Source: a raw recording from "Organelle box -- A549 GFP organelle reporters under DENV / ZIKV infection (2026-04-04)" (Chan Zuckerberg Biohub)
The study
Live A549 human lung adenocarcinoma cells, each well carrying one GFP-tagged organelle marker, were imaged in 3D on a spinning-disk confocal, either uninfected or infected with Dengue or Zika virus. The GOLGA2 line has two wells per condition.

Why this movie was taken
It is one of 18 Dengue fields for this marker (wells B2 and B5; this one is B2), part of a collection recording organelles and cell shape over time under three conditions. It was not chosen for what it shows. Left: GFP-tagged GOLGA2, a Golgi apparatus marker, as a maximum projection that may not span the whole cell depth, at gamma 0.7 and fixed contrast; the brightest parts can saturate. Right: label-free phase of the same field, one plane, reconstructed from brightfield. Scale 0.352 µm per pixel. Five frames, at 0, 6, 12, 18 and 24 h after the first; filming began a few hours after virus was added, dose not given. No channel reports which cells are infected. Cells can move, divide or detach unseen between frames. Bleaching, drift and focus are uncorrected.

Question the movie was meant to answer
Do the distribution and brightness of the Golgi marker, and the shape and number of cells, change over 24 h in a Dengue-exposed well, and how does this compare with Zika and uninfected wells?

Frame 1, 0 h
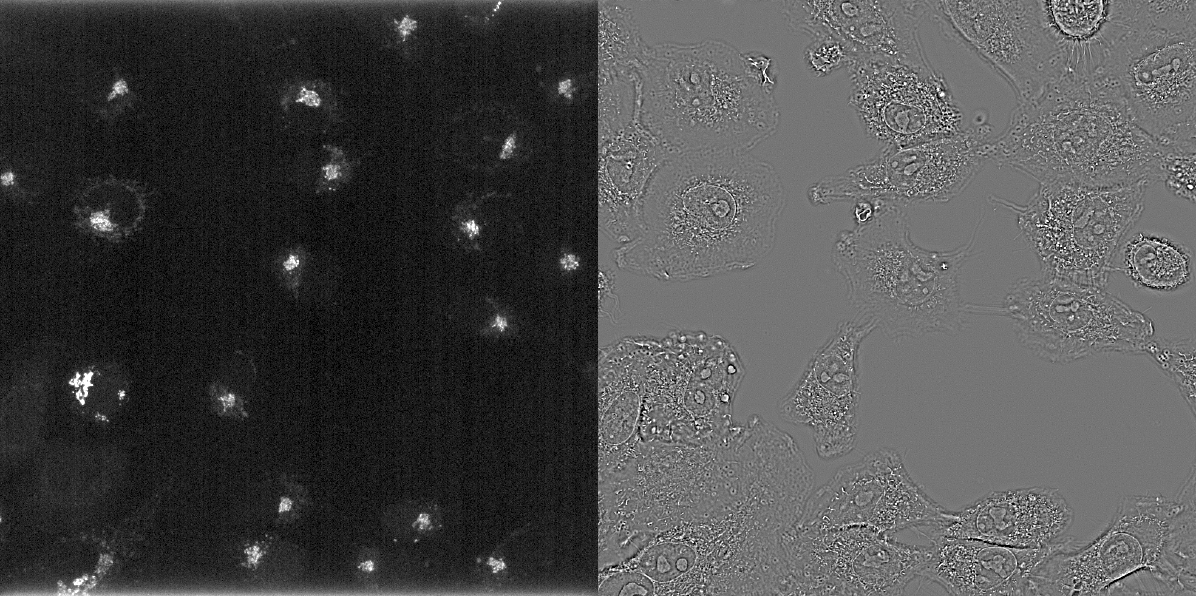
These A549 cells carry a GFP tag on GOLGA2 (GM130), a cis-Golgi matrix protein that helps tether vesicles arriving from the ER and link Golgi stacks into a ribbon. In interphase, microtubules and dynein normally gather that ribbon beside the nucleus, near the centrosome. In other work, Dengue replicates on remodelled ER membranes, and new virions pass through the Golgi, where furin cleaves their prM protein. The experiment asks whether this load alters the Golgi or the cells over a day.

A few hours after exposure, most cells still keep their Golgi as one compact cluster by the nucleus, and most are spread and attached, with open ground between groups. The cells already differ, though. A large flat cell has a compact Golgi plus a faint halo of signal around its nucleus, perhaps marker on ER or scattered vesicles. In the crowded, vacuole-bearing group, one Golgi is far brighter and broken into coarse lumps with separate pieces, which could reflect high expression, stress or infection. Two cells are rounded; one of them, at the side of the field, seems to keep a compact Golgi, which argues against mid-mitosis, when the ribbon normally disperses. Infection cannot be assigned to any cell, so this is a mixed starting point rather than an uninfected baseline.

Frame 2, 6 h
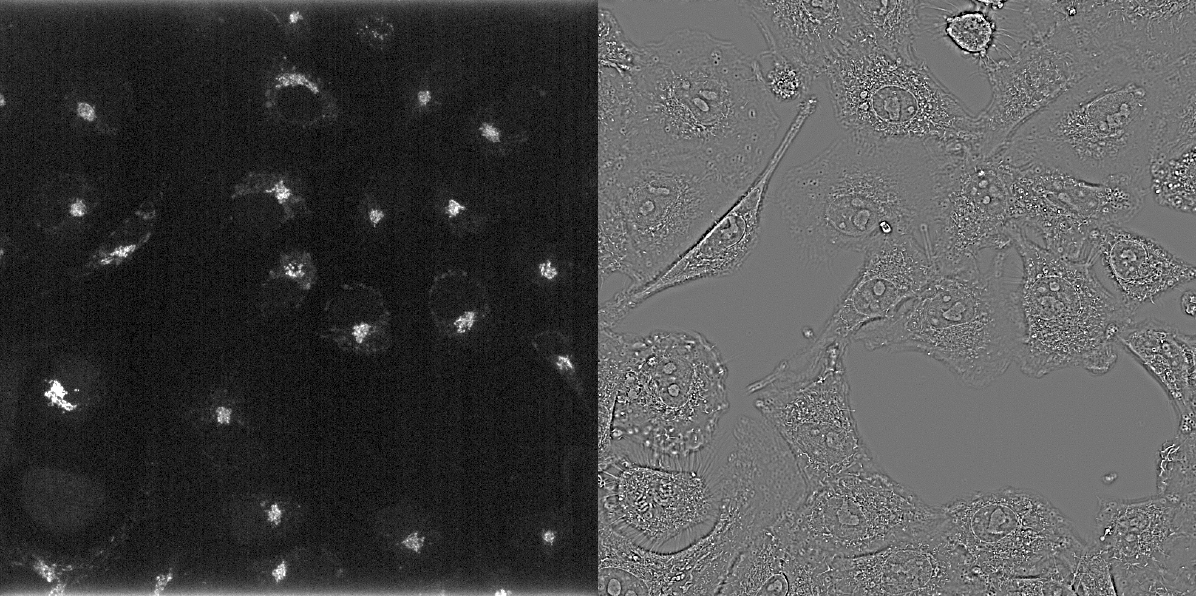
Most cells keep a gathered Golgi beside the nucleus, so there is no field-wide collapse at 6 h, but individual ribbons have changed shape. The cell near the top has probably loosened its cluster into an arc over the nucleus. A spindle-shaped cell, newly prominent at the left, carries its Golgi stretched along its long axis, as expected if the ribbon follows the microtubules of an elongating, perhaps migrating, cell. It may or may not be the large flat cell seen earlier.

The very bright Golgi is now more consolidated, with fewer separate pieces, which weakens the case for progressive fragmentation. The rounded cell at the side has probably re-spread with a compact Golgi, so its rounding was not terminal. At the top, a rounded cell holds only scattered, dim puncta, consistent with mitosis or death. A thick, contracted cell at lower left shows only haze. Cell number shows no clear loss, and none of these changes identifies infection.

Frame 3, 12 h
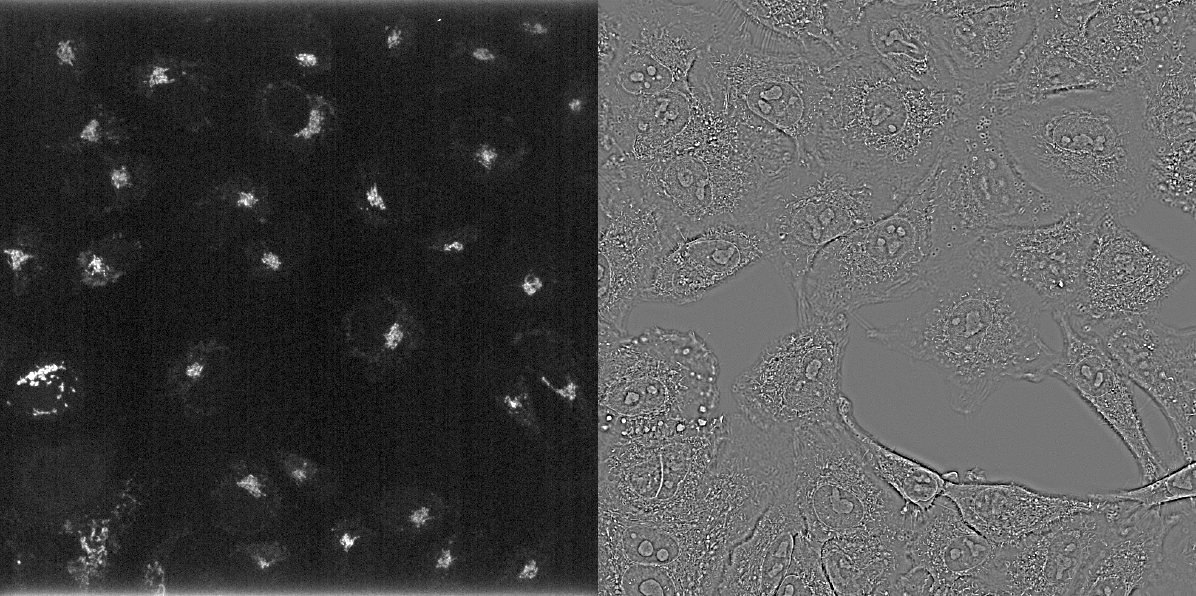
Most cells still hold one gathered Golgi beside the nucleus at 12 h, so the clustering of ribbons, normally driven by dynein, looks intact across the field, and departures remain cell by cell. The population is also growing: distinct Golgi bodies rise from about 25 to just over 30, and attached cells spread into the open ground, which shrinks by nearly half. Division, arrival from outside the field and re-spreading could all contribute.

The very bright Golgi has reopened into an arc of coarse lumps with separate pieces around its nucleus. Having consolidated at 6 h, it appears to fluctuate rather than fragment steadily; high marker expression, stress or infection could each contribute. At lower left, another Golgi is a loose, patchy network about 25 µm long. It was already drawn out and partly cut off by the field edge at 0 and 6 h, so its looseness need not be new. The arc-shaped ribbon near the top now lies along the side of its nucleus instead of over it but is still about 18 µm long, so it has moved round the nucleus without closing up.

The spindle shape is gone; a shorter cell with a compact Golgi and faint halo is probably the same cell re-spread. The rounded cell at the top has disappeared, and nearby attached cells carry gathered Golgi, which fits completed division but also detachment or migration. The lower-left cell with only haze has flattened yet still shows no distinct Golgi, perhaps because it expresses little marker.

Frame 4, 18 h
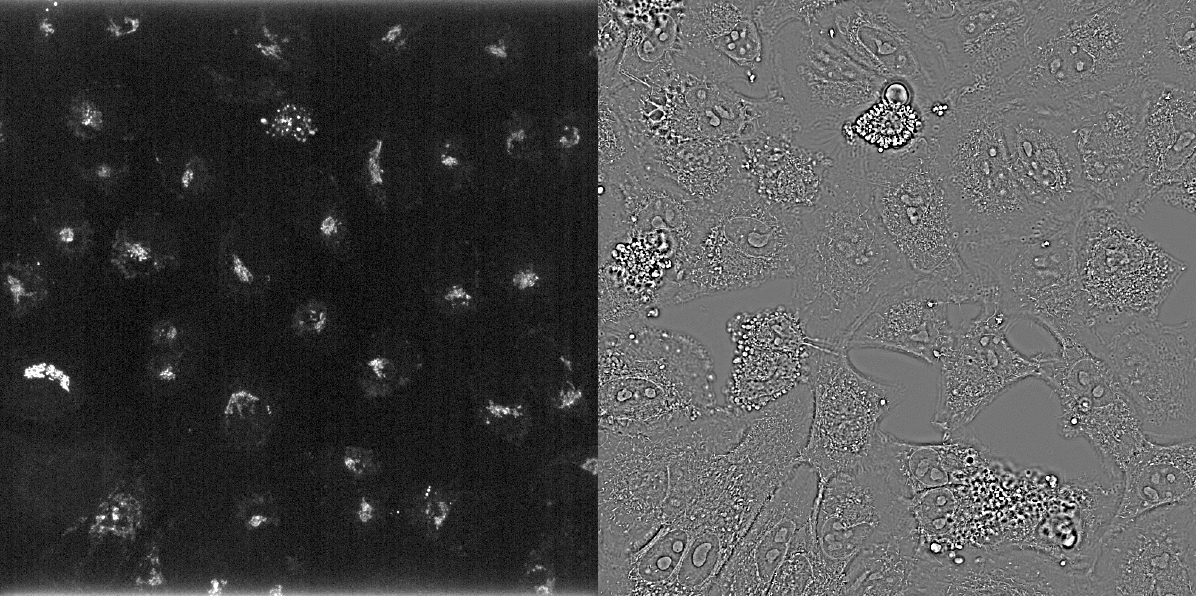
Between 12 and 18 h, several cells enter a stressed, possibly dying state while most keep a gathered Golgi. At least four cells or small clumps are now packed with coarse granules or vacuoles, and some have contracted. The clearest one, near the top, carries a rounded body like a bleb. Its Golgi is broken into separate round puncta, and it is probably the cell whose long ribbon lay along its nucleus at 12 h. Caspases cleave Golgi matrix proteins in other dying cells, so apoptosis is plausible, and the granules argue against ordinary mitosis. Dengue damage, imaging stress or spontaneous death could all contribute.

A milder change reaches beyond these cells. The typical Golgi spreads over a slightly wider radius than at 12 h, and more of them are bands, open rings or loose clusters, so ribbons are slackening in cells that still look healthy. Granularity does not always mean Golgi scattering: the granular cell or pair left of the gap holds two small clusters, and a cell at upper left has coarse vacuoles along one side of its nucleus but a gathered Golgi. The very bright Golgi has closed into a thick band again, supporting fluctuation, while the lower-left network remains loose. Healthy-looking cells have spread into the open ground, so attachment and motility persist.

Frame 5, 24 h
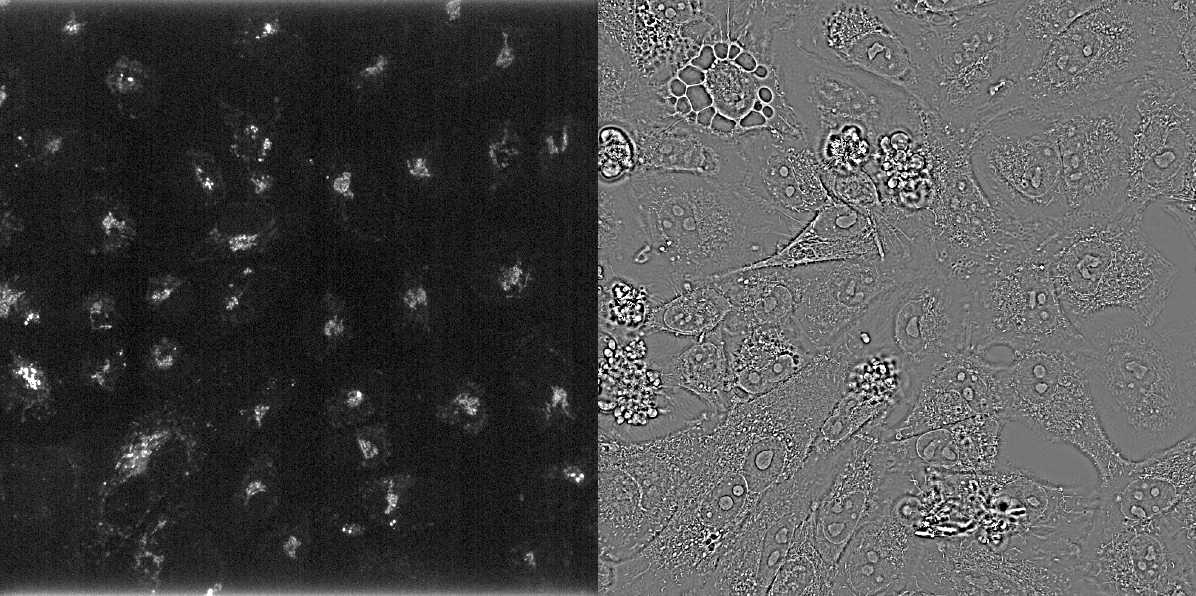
Some of the stressed cells now appear to be dying, while most of their neighbours keep a perinuclear Golgi and spread into the gaps. Near the top, the granular, blebbing cell has given way to two rounded clusters of blebs. One cluster still holds Golgi puncta, fewer and with less total signal than at 18 h, while the other shows no distinct marker. This fits apoptotic break-up in which Golgi fragments persist in the remains, and it strengthens the earlier suspicion, though one cell need not have produced both clusters. The very bright Golgi has changed from a thick band to a bright core with a dim scatter of pieces around it. It is only modestly dimmer, but a blebbed mass now lies over it, so that cell may be dying too.

A cell at upper left has filled its cytoplasm with large, clear vacuoles around the nucleus, yet keeps a perinuclear Golgi of loose, mostly dim pieces. It is probably the cell whose coarse vacuoles lay on one side at 18 h, which would mean the vacuoles enlarged and spread within six hours. Swollen endosomes or ER are possible. Zika causes such vacuolation in human myoblasts [PMC7508361], but infection is unproven here.

The lower-left Golgi remains loose. Its densest part is a patchy band more than 20 µm long beside one nucleus, and fine strands reach round a second, so the dispersal has not clearly reversed. Spread cells have largely filled the left gap, which hides any modest cell loss.

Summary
A549 cells normally hold the Golgi as one ribbon beside the nucleus, gathered by dynein on microtubules, and GOLGA2 reports its cis side. At 0-12 h most cells kept this arrangement, while a few ribbons opened or stretched. The brightest Golgi was lumpy at 0 h, consolidated at 6 h, opened into an arc at 12 h, closed into a band at 18 h and became a bright core with a dim scatter at 24 h. A lower-left Golgi was a loose network at 12-18 h and remained loose at 24 h.

From 18 h several cells became granular or contracted, and one near the top had a punctate Golgi. By 24 h blebbed clusters lay near its earlier position, one still holding Golgi puncta, which suggests apoptosis, and another cell had filled with vacuoles. Meanwhile other cells spread into open ground. Golgi bodies rose from about 20 to about 40, so local gain outpaced loss. The typical Golgi also became modestly wider at 18-24 h.

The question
Partly answered. In this field Golgi bodies loosen mildly from 18 h: their median radius rises by about 15% over the day, although most remain perinuclear. Marker signal per Golgi falls by about a third. Cell shape changes most at 18 and 24 h, with granular, blebbed and vacuolated cells. Golgi number nearly doubles, but division, migration and drift cannot be separated.

Compared with other fields of this collection, two more Dengue fields, one from each well, also loosen by about a tenth and gain granular or blebbed cells by 24 h. In two uninfected fields, both from one well, Golgi bodies become slightly tighter, granular cells stay rare, and Golgi number rises from about 20 to 50 and from about 35 to near 60. Their signal per Golgi also falls by about a third, so the dimming here is not specific to Dengue; bleaching or smaller Golgi in crowded cells could explain it. One Zika field shows similar blebbing, more loosening, greater dimming and the smallest gain, from 22 to 28. In other work, Dengue and Zika made GM130 staining diffuse in Vero and BHK cells by 48 h [PMC8648732]; the looser Golgi here may be a weaker or earlier form. These patterns suggest a virus-associated effect, but wells are few, crowding differs and no infected cell is identified, so no change can be assigned to Dengue in any one cell.

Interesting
1. A cell at 24 h has large clear vacuoles ringing its nucleus but keeps a perinuclear Golgi; it probably had coarse vacuoles at 18 h. Cells with many smaller vacuoles also appear in the other Dengue fields, and I saw no comparable vacuolated cells in the two uninfected fields. Swollen endosomes, macropinosomes or ER could produce this. The vacuolation is clear; its origin and any direct link to virus are unknown. Endosome and ER markers with viral-antigen staining, compared with uninfected wells, would separate these.

2. The brightest Golgi opens and closes between frames, and a ribbon stretched in a spindle-shaped cell is probably compact again six hours later, so an open Golgi need not mean a dying cell. Two other open ribbons did not clearly regather: one stayed loose, and the other probably became puncta in the blebbing cell. Crowding, cell-cycle stage, migration or stress could decide which path a cell takes. My confidence is low to moderate, because six-hour gaps make cell identity uncertain. Imaging every 10 minutes with nuclear, cell-cycle and infection reporters would test it.

3. Blebbed and granular masses lie against or over spread cells at 18-24 h while the layer keeps filling. Neighbours may be engulfing dying cells or closing the space they leave; simple overlap is equally possible. I hold this weakly. A caspase reporter with a pH-sensitive label on dying cells, imaged in 3D, would show whether uptake occurs.

